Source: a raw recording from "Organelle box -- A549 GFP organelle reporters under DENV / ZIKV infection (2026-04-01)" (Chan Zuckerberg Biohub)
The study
Live human A549 lung adenocarcinoma cells, each well carrying one GFP-tagged organelle marker (SEC61B, TOMM20, EEA1 or CLTA), are filmed uninfected or after adding Dengue or Zika virus, with two wells per condition for this marker.

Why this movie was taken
It is one of 16 uninfected control fields for EEA1 (wells C1 and C2; this one is C1), for comparison with Dengue (C3, C4) and Zika (C5, C6) fields. It was not selected for any event. Left: GFP-tagged EEA1, a marker for early endosomes, as a maximum projection that may not span the whole cell depth; it is reduced in size, with gamma 0.7 and fixed contrast, and the brightest parts can saturate. Right: label-free phase, one plane of the same field. Spinning-disk confocal, 0.352 µm per pixel. Only 4 frames, at 0, 6, 12 and 18 h after the first; cells can move, divide or detach unseen between them. No virus was added to this well, and no nuclear, membrane or infection marker is shown. Bleaching, drift and focus are uncorrected. Fields of one well may overlap and are not independent replicates.

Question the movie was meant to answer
Without virus, what do the EEA1 signal and the cells' number, shape and arrangement look like over 18 h, and does anything change?

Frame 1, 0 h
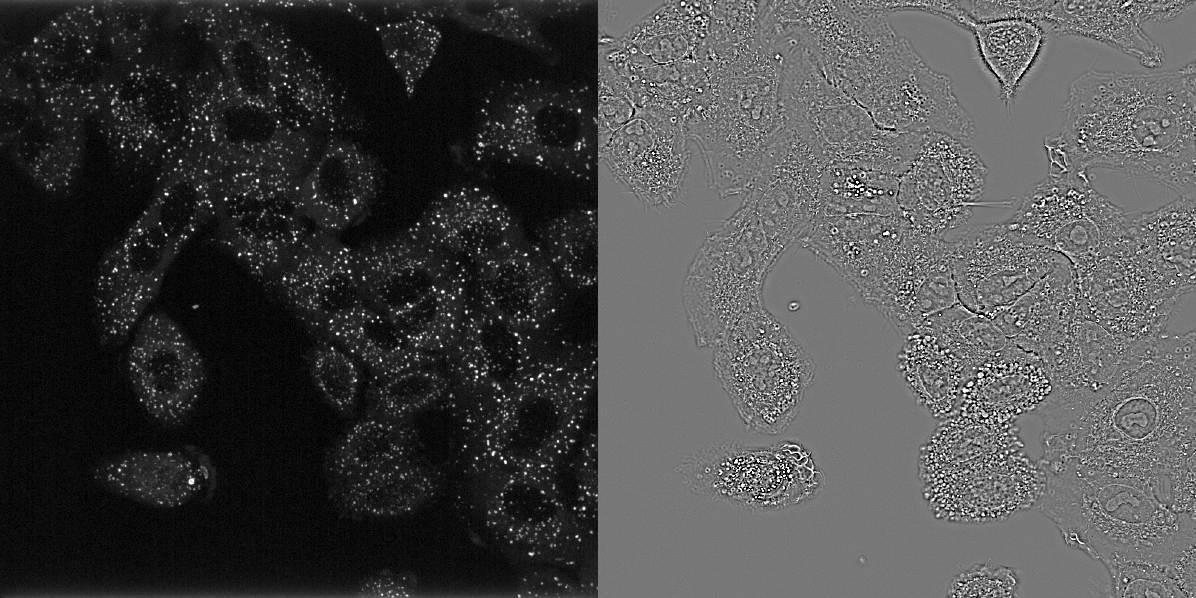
These A549 cells each hold many separate early endosomes, the compartment that receives material taken in at the plasma membrane; one frame shows that compartment, not the traffic through it. EEA1 normally cycles between cytosol and membrane: active Rab5 and the lipid PI3P recruit it to early endosomes [PMC12162657], where it tethers incoming vesicles so they can fuse before cargo is recycled or sent toward lysosomes. Both pools appear here, as bright puncta on a faint cytosolic haze that is largely excluded from the nuclei. The few puncta over nuclei probably lie above or below them, flattened in by the projection.

The endosomes are scattered through the cytoplasm rather than gathered into one cluster, and puncta and haze vary between cells, perhaps through differing expression or thickness. The cells form a subconfluent epithelial sheet with open substrate left to spread into. Most are flat with clear nuclei, but several are compact and packed with granules in phase, possibly vesicles or lipid droplets, and their EEA1 puncta tend to be dimmer than average. A steep, triangular cell with one visible nucleus juts into the upper gap. One isolated cell below the sheet has coarse vesicles or blebs at one end and may be stressed. I see no clear mitotic figure.

Dengue and Zika enter other cells largely by endocytosis, so this virus-free well tests how much endosomes and cell arrangement change on their own.

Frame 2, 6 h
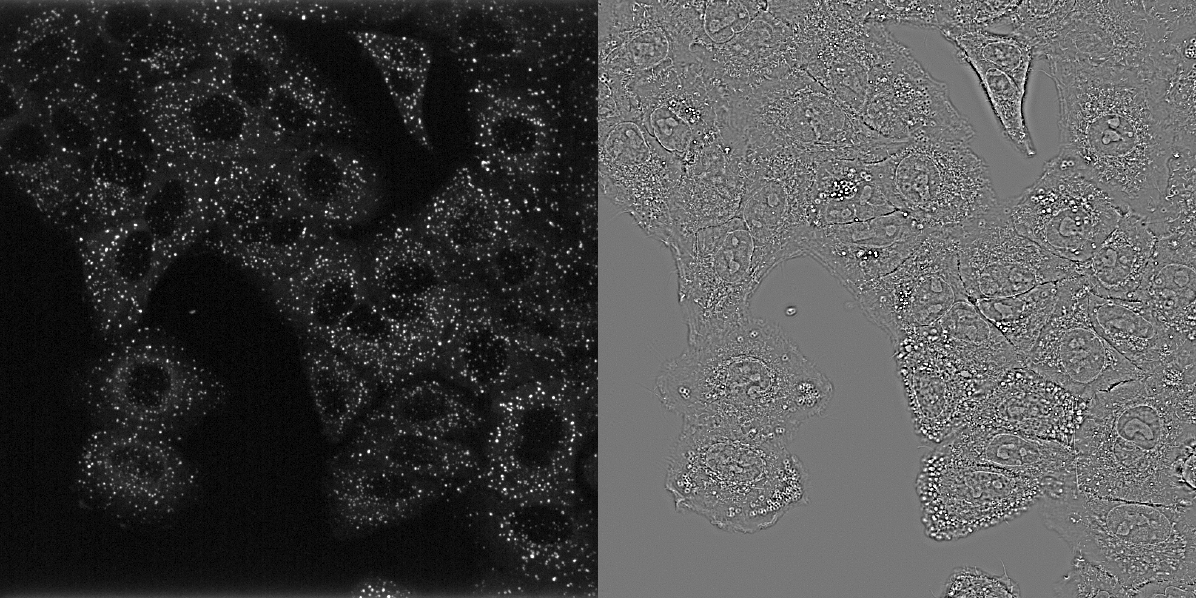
The cells have spread and at least one has probably divided, while their early endosomes have stayed many and separate. The steep triangular cell in the upper gap showed one nucleus at 0 h and now holds two, side by side, with EEA1 puncta around both and packed between them; an unseen mitosis fits best, though a second cell sliding in is possible. A cell cut by the right edge is rounded up and phase-bright, as cells are in mitosis, but detachment or stress could look the same.

The compact cell below the sheet is now broad, with a thin skirt of cytoplasm around a clear nucleus. The isolated cell I thought might be stressed is most likely the one now spread beneath it and touching it, so its vesicles or blebs were probably not a sign of death. Cells at the lower sheet edge have spread a little but remain packed with granules. Gaps on the sheet's right side have narrowed, and cells now cover about 80% of the field, up from 73%. Actin-driven protrusion and new substrate adhesions probably power this, perhaps as continued settling after plating.

EEA1 puncta follow the redistributed cytoplasm: in the two spread cells they are densest around the nucleus and sparse in the margin, probably because the margin is thin. Typical punctum size and brightness have not changed across the sheet, so endosome organisation appears to tolerate large shape changes without virus.

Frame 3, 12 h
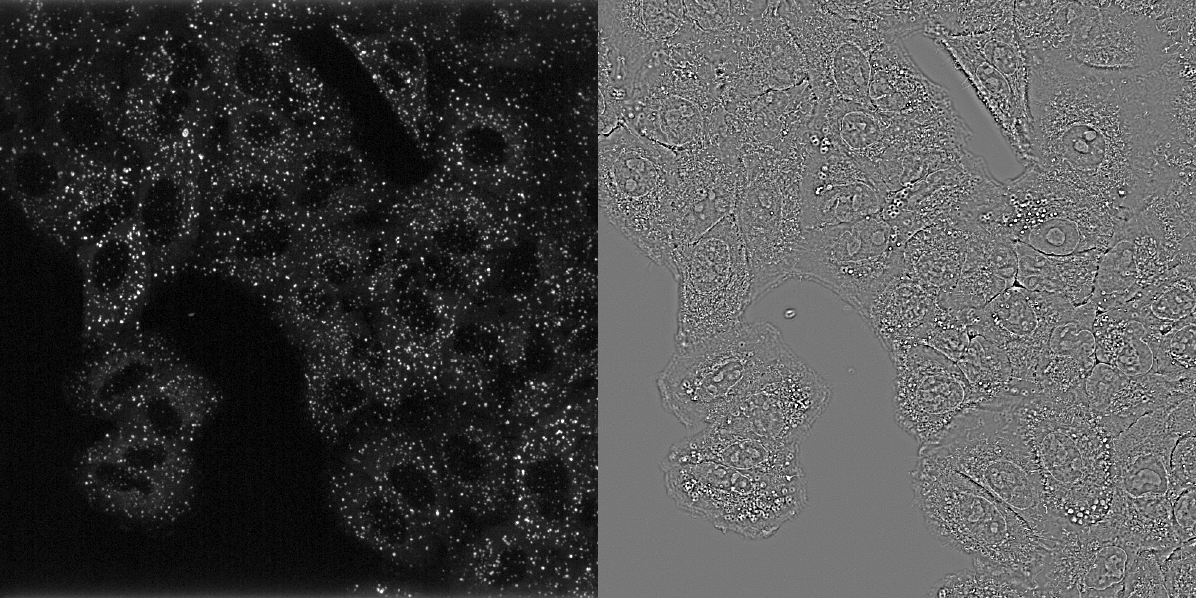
Cell division probably continues beside spreading. Each of the two spread cells below the sheet had one large nucleus at 6 h, but each of their territories now contains two smaller nuclei, visible in phase and as paired dark gaps in the EEA1 haze. The combined footprint has grown only about 3%, so two unseen mitoses fit best. Whether the daughters have separated is open: the bright phase lines between the paired nuclei follow the nuclear outlines, with no clear cell border running on through the cytoplasm, so one or both could be binucleate. Arrival of a sheet cell could explain the upper pair, but is less likely for the more isolated lower one. EEA1 puncta surround all four nuclei, as expected if the endosome population was shared out at mitosis and rebuilt.

The two nuclei in the triangular cell's territory both persist. Where the rounded cell sat at the right edge there are now two small rounded outlines, possibly its daughters, though the edge cuts them off.

The sheet has closed more of the upper gap. At its lower free edge two flat, granule-poor cells with a clear dark border between them have replaced the granular ones, while a granule-ringed cell lies just behind them and another granular cell keeps its place above. Flattening with loss of granules, or cells changing places, could each explain this.

The large cell near the lower right keeps brighter puncta than its neighbours, but endosomes remain separate and dispersed, with no sheet-wide enlargement or clustering.

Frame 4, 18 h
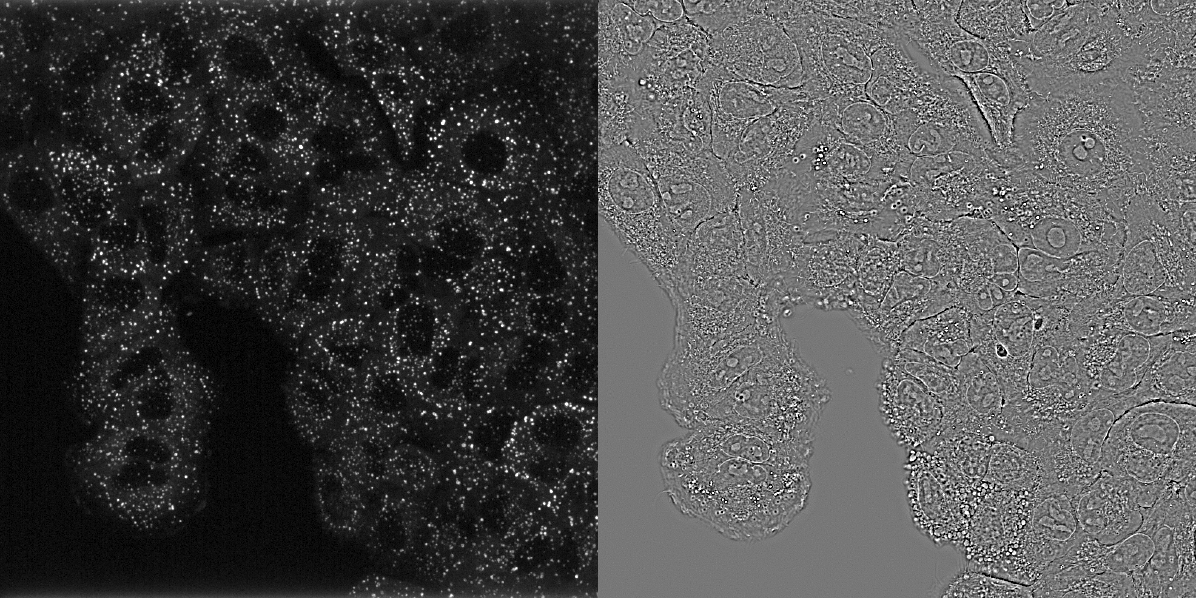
The sheet is still spreading and joining up, and another cell has probably divided. The neck cell linking the sheet to the four-nucleus group held one nucleus, with coarse texture, at 12 h; two nuclei now lie one above the other along that strip, with EEA1 puncta banded between them, so an unseen mitosis or a cell moving in has lengthened it. At its narrowest the neck has widened from about 39 to 45 µm, so sheet and group now form a continuous band of cells. Cells have also advanced into the head of the bay beside it, and the upper gap is a narrow slit. Actin-driven protrusion and new cell-cell contacts probably drive this. All four nuclei of the lower group persist, and the lower pair now touch with no clear cell border between them, so a binucleate cell from failed cytokinesis remains a real possibility there.

The sheet's lower free edge is again packed with granules, probably vesicles or lipid droplets, and as at 0 h the EEA1 puncta there are dimmer than average. Since granular cells lay just behind this edge at 12 h, exchange of places is at least as likely as cells refilling with granules.

Early endosomes remain dispersed. Over 18 h their density has risen from about 5.7 to 7.6 per 100 µm² of covered area as the sheet fills in, with typical size and brightness unchanged. The large upper-right cell is an exception: its perinuclear puncta are brighter than at 12 h, perhaps through more EEA1 recruitment or a focus difference. Without virus, cell arrangement changes far more than endosome organisation.

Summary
A549 cells take in material at the plasma membrane and sort it through early endosomes, to which active Rab5 and PI3P are known to recruit EEA1. At 0 h the cells form a subconfluent sheet, each with many separate EEA1 puncta, a faint cytosolic haze and dark nuclei. By 6 h the compact cells below the sheet have flattened, one probably being the cell I first suspected was stressed, gaps are narrowing, and the triangular cell in the upper gap has gone from one nucleus to two. Actin-driven protrusion and new adhesions probably power the spreading. By 12 h the territories of the two spread cells each hold two nuclei, so unseen mitoses fit best, but complete separation of the daughters is not shown. By 18 h the neck between sheet and group also has two nuclei where it had one, sheet and group form a continuous band of cells, and the upper gap is a slit. Throughout, endosomes follow the redistributed cytoplasm and stay numerous and dispersed, so their organisation tolerates spreading and probable division.

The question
Partly answered. Without virus, EEA1 marks many small, scattered endosomes in all four frames, with no sheet-wide enlargement, brightening or clustering. Puncta do become more numerous: about 1.6-fold in the field, and from 5.7 to 7.6 per 100 µm² of covered area. The other uninfected fields I compared, from both wells, also rise, so this is a baseline drift to allow for when judging virus; it may reflect more cells packed together, expression or focus. The cells change more: they cover 73% of the field at 0 h and 86% at 18 h, change shape, and gain nuclei in each interval, in at least four places in all. Cell number probably rises, but without nuclear or membrane markers, and with cells crossing the field edges, I cannot give a firm count. Six-hour gaps hide endosome dynamics, saturation and projection limit brightness, and this field alone cannot show how virus differs.

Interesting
1. One nucleus becomes two in the triangular cell (0 to 6 h), both spread cells (6 to 12 h) and probably the neck cell (12 to 18 h). Division fits best and the sheet looks proliferative, but no mitosis was caught in these cells. In the lower pair the nuclei touch without a visible border, so it may be binucleate. Filming every 10 minutes with nuclear and membrane markers would test this.

2. The large cell near the lower right has bright puncta in all four frames, and the large upper-right cell's perinuclear puncta brighten by 18 h. Higher EEA1 expression, more PI3P or altered endosome fusion could explain this. The difference is clear, its cause unknown. Full z-stacks with a PI3P probe, endogenous EEA1 staining and labelled transferrin uptake would help.

3. Granule-packed cells are prominent at the lower free edge at 0 and 6 h, lie partly behind two flat cells at 12 h, and are back at that edge by 18 h, with rather dim EEA1 puncta. Cells swapping places could explain this without granules being lost or remade. The granules may be lipid droplets or multilamellar bodies; A549 cells can form both, the latter after weeks of culture [PMC5085087]. Lipid and acidic-organelle dyes with cell tracking could decide.

